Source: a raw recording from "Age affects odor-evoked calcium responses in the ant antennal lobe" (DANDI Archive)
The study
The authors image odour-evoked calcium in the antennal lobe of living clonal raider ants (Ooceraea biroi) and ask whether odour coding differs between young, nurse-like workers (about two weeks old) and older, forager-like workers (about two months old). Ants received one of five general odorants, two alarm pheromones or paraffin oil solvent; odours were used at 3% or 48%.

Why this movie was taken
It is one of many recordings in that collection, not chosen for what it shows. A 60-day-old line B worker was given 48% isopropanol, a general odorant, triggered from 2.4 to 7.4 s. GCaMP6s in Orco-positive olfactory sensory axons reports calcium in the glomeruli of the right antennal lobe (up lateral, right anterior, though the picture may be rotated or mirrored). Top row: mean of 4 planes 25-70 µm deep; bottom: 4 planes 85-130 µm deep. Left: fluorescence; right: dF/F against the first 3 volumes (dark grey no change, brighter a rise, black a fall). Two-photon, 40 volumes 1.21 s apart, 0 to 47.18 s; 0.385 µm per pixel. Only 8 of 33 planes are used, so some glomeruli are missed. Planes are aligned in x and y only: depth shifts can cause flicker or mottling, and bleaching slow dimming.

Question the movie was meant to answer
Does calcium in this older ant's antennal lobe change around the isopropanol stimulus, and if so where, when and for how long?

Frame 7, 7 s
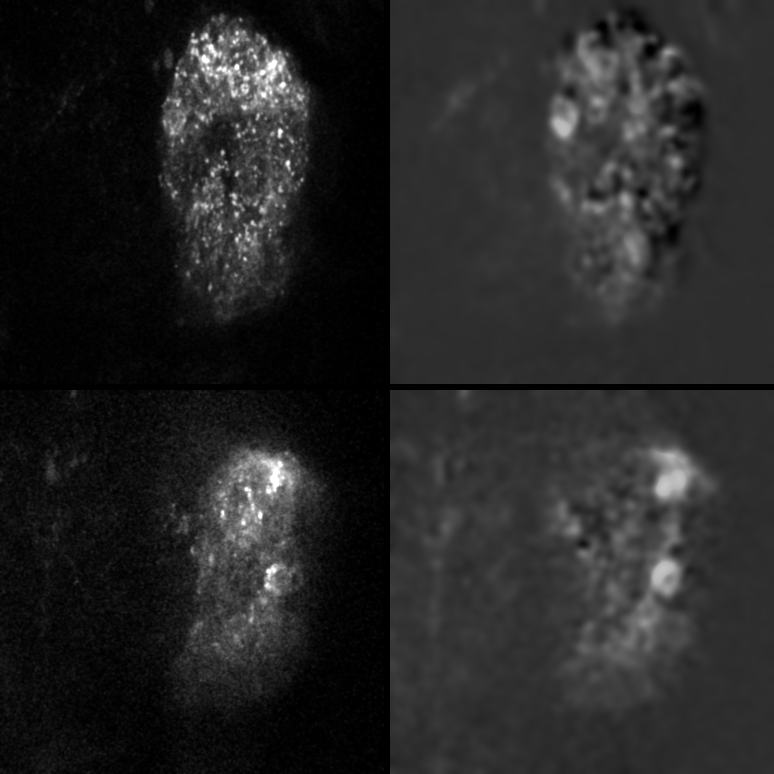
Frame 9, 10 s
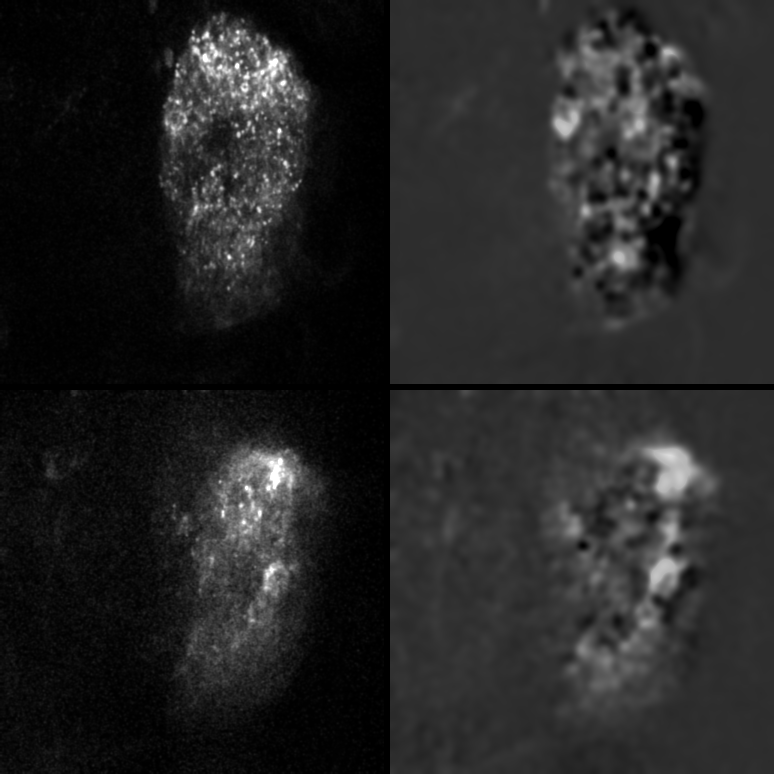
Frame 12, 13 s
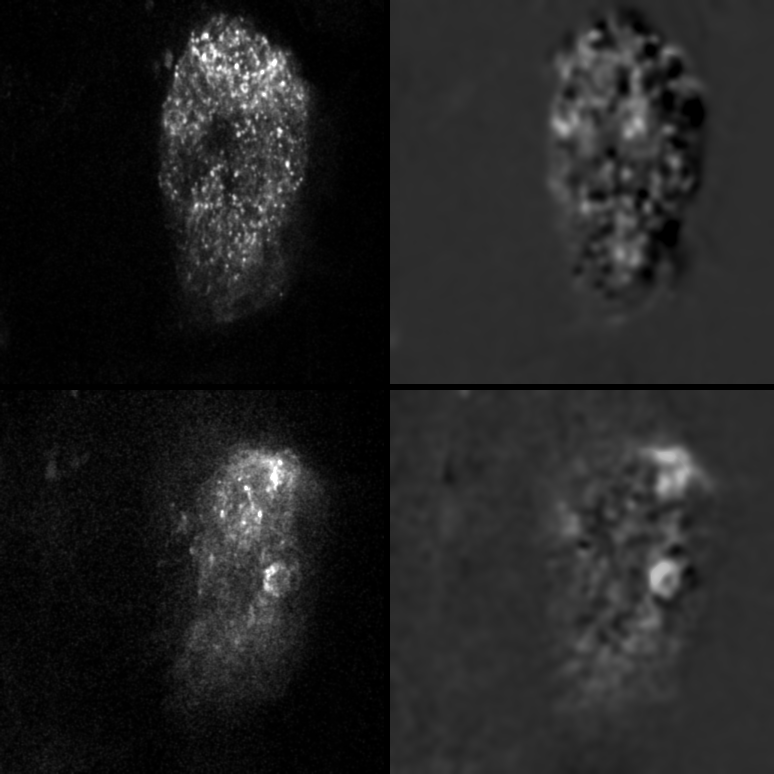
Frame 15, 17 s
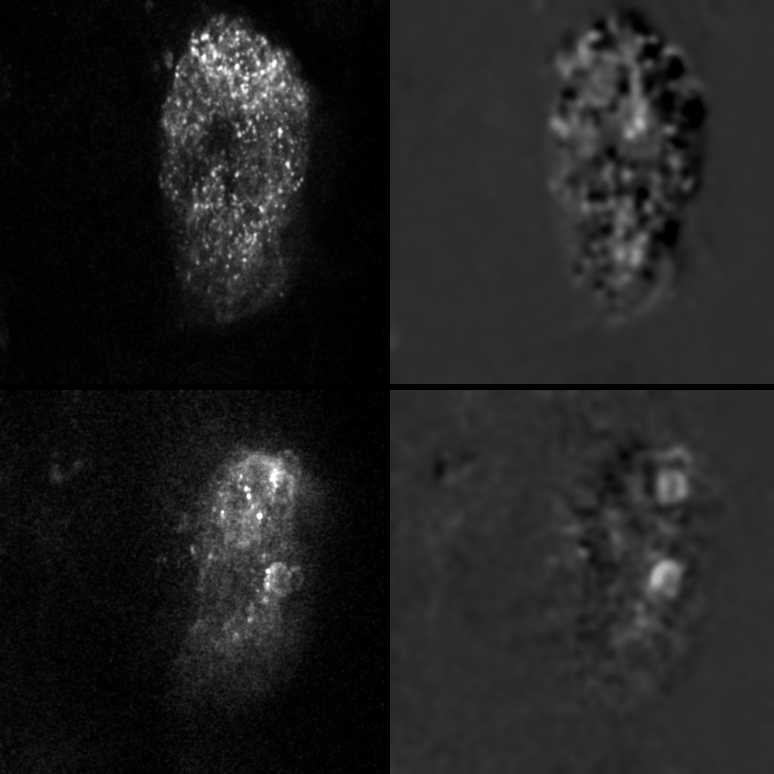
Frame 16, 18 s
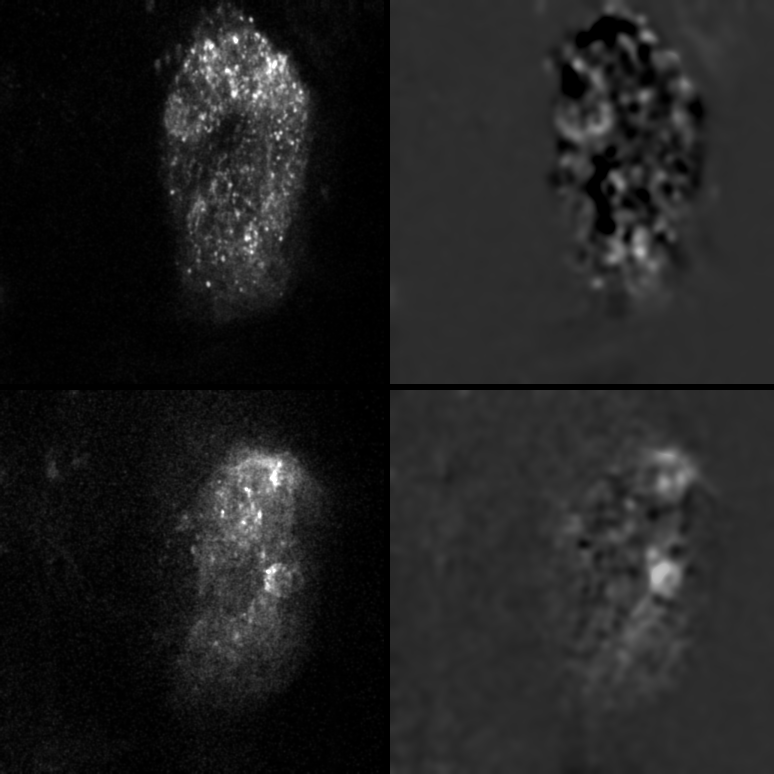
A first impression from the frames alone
Sensory terminals at three glomeruli recover from one isopropanol stimulus at very different rates. In the frames all three sites are strong by frame 7. The shallow flank site is weak by frame 12. The edge site is clearly reduced by about frame 24. The ring is still raised near frames 24-25, about 20 s after the trigger should have ended. GCaMP6s normally decays within a few seconds, so sensor lag alone probably cannot explain this. One shared lingering odour plume would need very different receptor sensitivities to produce the spread. Inference: either receptor-specific after-firing, with low-threshold receptors reading the tail of the plume, or slow calcium clearance in particular terminals. If it is firing, the lobe carries a trace of the odour that changes composition over time.

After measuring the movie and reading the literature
One odour, three glomeruli, different recovery speeds
In one ant's smell centre, isopropanol lit up three spots that faded at different speeds in both of two trials, but odour lingering at the antenna could still be part of the reason.

What cannot be decided comes first. Odour at the antenna was not measured, spiking was not recorded, and the glomeruli could not be matched in other ants, so the cause and the generality are untested.

What is seen is a difference in recovery, in 2 of 2 isopropanol trials in one older ant. Three sites respond to a five-second puff: one on the flank in the shallow planes, one at the edge and one ring-shaped in the deep planes. They peak together near 8.5 s and then part. By 21-25 s the flank keeps 11% of its peak, the edge 36% and the ring 76%. Decay constants are about 7, 11 and 30 s, or 6, 10 and 21 s after surround correction; in the repeat about 6, 15 and 28 s over the first 25 s.

The brain jumps in depth, and the frames used as the display baseline are themselves shifted. Removing jump frames and using a late reference at the same depth leaves the ring signal in place in the main movie (r=0.91), far above background (0.30 against at most 0.08). The repeat is weaker: its raw ring excess is within background, and one fit over the full recording puts ring and edge level. The edge disc is also uneven; one quadrant fades as slowly as parts of the ring. Averaging planes 15 um apart could mix sources there. So flank versus ring is firm, and the edge as a separate middle class is less so.

Why do they differ? I first thought the open loops between rise and fall excluded one lingering odour read with different sensitivities. An explicit model showed otherwise: a small residue, different sensitivities and one slow sensor reproduce all three traces. It needs twice the parameters and its ring sensitivity shifts between trials, so I still favour glomerulus-specific off-kinetics, at about 0.55 against 0.35. Calcium alone cannot separate continued firing from slow clearance. A late ethanol response at the edge hints at after-responses, but is one drifting trial.

Ant B shows no slow site and ant C is too noisy, so nothing is claimed beyond this ant.

The source paper reports one slower decline, for 3-hexanone with age, not this. Ant projection neurons with glomerulus-dependent return times and prolonged responses in fly sensory axons are already known. This is a modest new case of a known kind. The next tests are a photoionisation detector at the antenna, sensillum recordings, and all 33 planes of the three repeats.

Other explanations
1. Shared lingering odour read with different sensitivities and steepness, through one common slow sensor filter. FOR: a check shows it can reproduce all three traces, with a slow residue of roughly 5-12% of the odour. AGAINST: needs twice the parameters, and the fitted ring sensitivity is not stable between trials (half-activation about 0.03 in main, about 0.5 in the repeat). About 0.35; likely a contributor.
2. Slow calcium clearance at particular terminals (inside the best explanation). FOR: site-specific exponential fits. AGAINST: edge rises after the odour in the ethanol trial (0.04 at frames 5-7, 0.22 at frames 11-13), which passive clearance would not give; one trial with drift, and other lobe pixels rise as high (98.7-99.2 percentile), so weak. About 0.25.
3. Flank cut short by adaptation or presynaptic inhibition. FOR: known inhibition at fly terminals. AGAINST: flank tau of 6-7 s is not unusually fast. Not excluded; about 0.15, also inside the best explanation.
4. Depth motion, baseline, bleaching, surround light. AGAINST: frame exclusion, surround ratio, late reference, repeat. About 0.05 for flank versus ring; larger for edge versus ring.
5. Mixing by projection: each panel averages 4 planes 15 um apart. Edge disc heterogeneity makes a mixture plausible there. It could make the intermediate edge value, not the flank-ring contrast alone.
6. GCaMP6s lag or saturation. AGAINST: in the repeat edge peaks at about 1.3 dF/F and ring at 0.58, yet ring is not faster in that window. About 0.03.

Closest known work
Nearest: PMC2841603 (opened), Camponotus fellah projection neurons: time courses vary with glomerulus and odour, from phasic to slow return over several seconds and prolonged tonic. Same: ant lobe, glomerulus-dependent duration. Differs: second-order neurons, 1 s stimuli, aliphatic odours.
PMC5960692 (opened): Drosophila ORN axon calcium shows on, off and prolonged responses, odour-specific after offset, with pulses checked by photoionisation detector. Same compartment; differs in species and indicator, and most glomeruli return within 20 s.
PMC4994068 (opened): strong odour gives sustained fly OSN firing; lingering odour versus internal cascades left open.
PMC3499765 (opened): fly OSN dynamics depend on receptor type.
PMC11265976 (opened): slower 3-hexanone decline in one glomerulus with age.
PMC10334690 (Hart 2023): not readable.
Left as new: the spread among ant sensory axons within single isopropanol trials, repeated once in one ant.

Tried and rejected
Rim moving into plane as cause of the ring tail: rejected in main, weaker in the repeat. Common decay constant: rejected. My first argument, that open rise/fall loops exclude a shared odour plume, was withdrawn after the explicit model in a check fitted. Edge as one homogeneous site: not supported. Exact ring tau: not claimed. Repeat after 25 s and ethanol after about 19 s: unusable, depth jumps. Matching glomeruli in other ants: failed.

